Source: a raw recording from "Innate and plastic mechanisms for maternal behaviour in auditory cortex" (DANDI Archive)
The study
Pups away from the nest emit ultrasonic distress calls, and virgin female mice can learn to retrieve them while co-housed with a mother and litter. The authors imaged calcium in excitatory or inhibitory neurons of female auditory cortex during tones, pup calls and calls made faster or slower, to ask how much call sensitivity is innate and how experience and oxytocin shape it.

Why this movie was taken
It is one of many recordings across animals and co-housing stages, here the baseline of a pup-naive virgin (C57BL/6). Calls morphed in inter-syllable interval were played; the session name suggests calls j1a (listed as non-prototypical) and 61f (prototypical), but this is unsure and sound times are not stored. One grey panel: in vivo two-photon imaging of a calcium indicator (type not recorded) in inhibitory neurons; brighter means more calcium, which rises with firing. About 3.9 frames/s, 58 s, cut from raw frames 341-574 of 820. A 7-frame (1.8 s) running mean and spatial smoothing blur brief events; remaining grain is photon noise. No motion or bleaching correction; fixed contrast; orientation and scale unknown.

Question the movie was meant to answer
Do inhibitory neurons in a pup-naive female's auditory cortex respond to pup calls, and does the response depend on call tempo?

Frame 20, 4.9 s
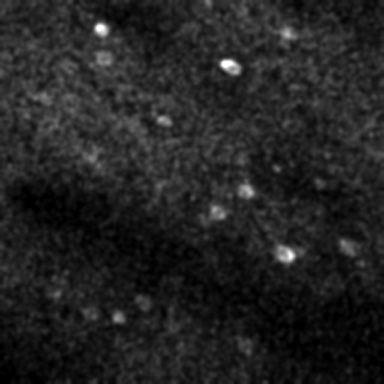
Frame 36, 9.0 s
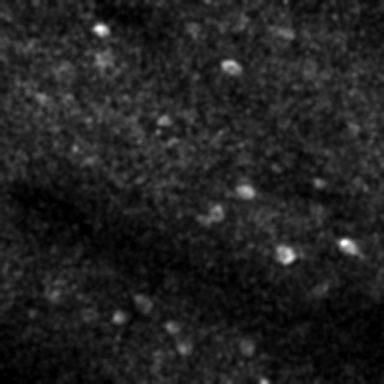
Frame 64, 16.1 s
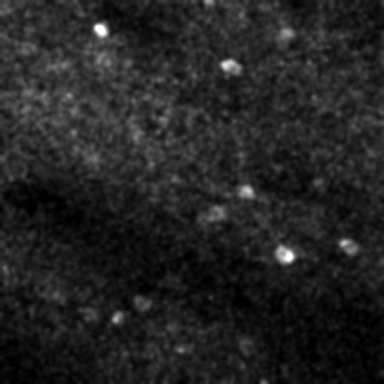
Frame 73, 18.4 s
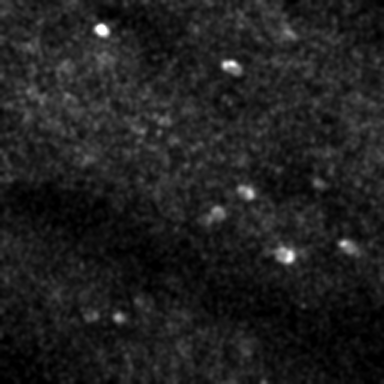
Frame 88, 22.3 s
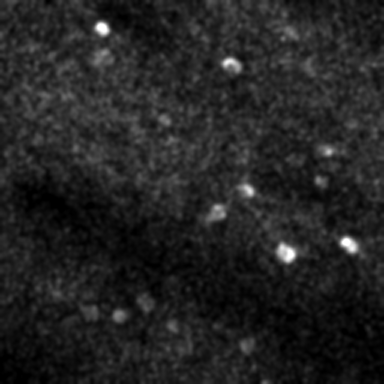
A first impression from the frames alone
Interneuron processes brighten on a fixed 40-frame cycle in a pup-naive virgin. Seen: the diffuse haze starts to rise near 4.1, 14.3, 24.6, 34.8, 45.1 and 55.3 s, six times at about 10.2 s spacing, by roughly 10-40%, cresting one to two seconds later. The right-hand neuropil often follows weakly or not at all. From the notes: five other recordings in this study brighten at the same phase of a 40-frame cycle, which spontaneous rhythms in separate animals would not share. Inference: a scheduled trial event drives calcium in interneuron dendrites and axons. If that event is a call, inhibitory processes are sound-driven before any pup experience, and the locking is more reliable in the neuropil than in somata. The restricted area could be a local input zone or a local depth effect. A sound-evoked movement or trial-start cue is not excluded.

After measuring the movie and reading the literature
Patch of inhibitory tissue brightens on recording clock
In the hearing cortex of a female mouse with no pup experience, the haze around inhibitory cells in one region brightened at all six ticks of a 10-second recording clock that also marks activity in two other mice, probably because of the scheduled sounds, although sound times and a silent control are missing.

What cannot be tested comes first. Sound times are not stored, and there is no silent session, second channel, depth correction or behaviour record. The cause is therefore inferred.

What is seen is a clock. In the upper-left haze of this field, fluorescence rises at 6 of 6 multiples of 40 raw frames, by 5 to 38%. Rigid motion correction leaves this unchanged, and 40 frames is the strongest period. The left rises more than the equally deep-grey right at 6 of 6 ticks and at 0 of 5 mid-cycle points. The picture is less tidy than the reader described. Two events are weak, 3 of 9 left-hand peaks fall off the clock, and the right has its own peak near phase 32 in 4 of 6 cases, which one call per cycle does not explain. On this clip alone the evidence is moderate (p=0.011; p=0.07 for all six).

Five other sessions support the clock. Whole-field haze rises at 25 of 29 ticks, and at 29 of 35 with the main movie, against 3 of 33 a quarter-cycle later. Four repeat it clearly, one weakly. Phase agreement holds with the mouse as the unit (p=0.016, n=3). The period may have come from these same recordings, so this is not a blind replication. The running mean blurs onsets but cannot fix their phase to the frame counter.

A scheduled event is thus very likely, and pup-call playback the best candidate. Movement evoked by the event is a real rival: the image shifts slightly in the same direction at 6 of 6 ticks, and sound-evoked movements explain sound-evoked activity in visual cortex.

The local zone is stable but perhaps not special. rec_15980903 is the same field at first retrieval and has a similar map (r=0.87). Yet the map also appears at other phases and matches overall variability (r=0.95 and 0.85), so it may simply be the more active or better-focused part.

Are these dendrites and axons? Discs away from detected spots rise by 22%, but soma-like spots in the zone lock too, so out-of-focus cells may contribute. Neuropil is not shown to be more reliable than somata field-wide.

The source paper could not be opened. Its abstract implies inhibitory call responses in naive females. Stimulus-driven neuropil is known in visual cortex (PMC5519560), and labelled-interneuron neuropil in striatum (PMC6338468). What remains new is small: an uneven, clock-locked inhibitory neuropil signal in one auditory cortical field, seen in two sessions.

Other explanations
1. Sound-evoked movement or arousal (25%). For: x displacement has the same sign at 6 of 6 ticks in the main movie; sounds evoke body movements that predict sound-evoked V1 activity (PMC9905016). Against: jitter shows no consistent rise, template match is flat over the cycle, and UL exceeds UR in 6 of 6. Not excluded.
2. Image artefact from axial motion, laser or detector (8%). For: no second channel; x displacement as above; in rec_15980669 brightness covaries with displacement (r=0.53). Against: in-plane correction changes nothing, a similarly bright region barely steps. UL brightening may itself bias the registration (inference).
3. Spontaneous rhythm (3%). For: off-clock peaks; clip-only p=0.011. Against: common frame-counter phase in 3 mice.
4. Out-of-focus or scattered soma light rather than processes (35% as main source). For: several UL soma-like spots lock too. Against: discs away from detected spots rise by 22% (n=65).
5. Trial-start cue such as a shutter sound (7%). Not testable.
6. General high-activity zone rather than an input zone selective for the event. Favoured for the map itself: step map and variability map r=0.95 and 0.85.

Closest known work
Nearest opened: PMC5519560: stimulus-driven neuropil in mouse V1, more reliable than nearby somata and coherent over 200 um. Same: stimulus-locked neuropil. Differs: vision, unselective labelling, broad rather than local. Left as new: only that inhibitory-labelled neuropil in auditory cortex of a naive female follows the trial clock unevenly across one field.
PMC6338468 (opened): neuropil of a selectively labelled interneuron class (striatal cholinergic) reports collective spiking. Differs: striatum, no sound.
PMC8322099 (opened): PV and SOM cells in auditory cortex respond to sounds; somata, background subtracted, harmonics.
PMC6901683 (opened): auditory cortex, neuropil used for correction only.
PMC13321355 (opened): states that naive virgins lack time-locked call activity in left A1; a contrast, not about inhibitory processes.
PMC8387235 (opened): co-housing increases left auditory cortex call responses.
PMC9905016 (opened): movement rival.
PMC7677212 (source): not opened. PMC6795264: could not be opened.

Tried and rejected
Whole-field average in the main movie: mixed 20/40-frame rhythm, because UR peaks mid-cycle. A 20-frame cycle common to all movies: explains at most 22% of variance in any, and 13 of 30 mid-cycle steps are up. In-plane motion and brightness scaling as full explanations: not supported, but the consistent x displacement stays open. UL map as proof of sound drive: rejected; it follows general variability. Neuropil generally more reliable than somata: not established. My first statement that displacement shows no cycle was too strong and is withdrawn.

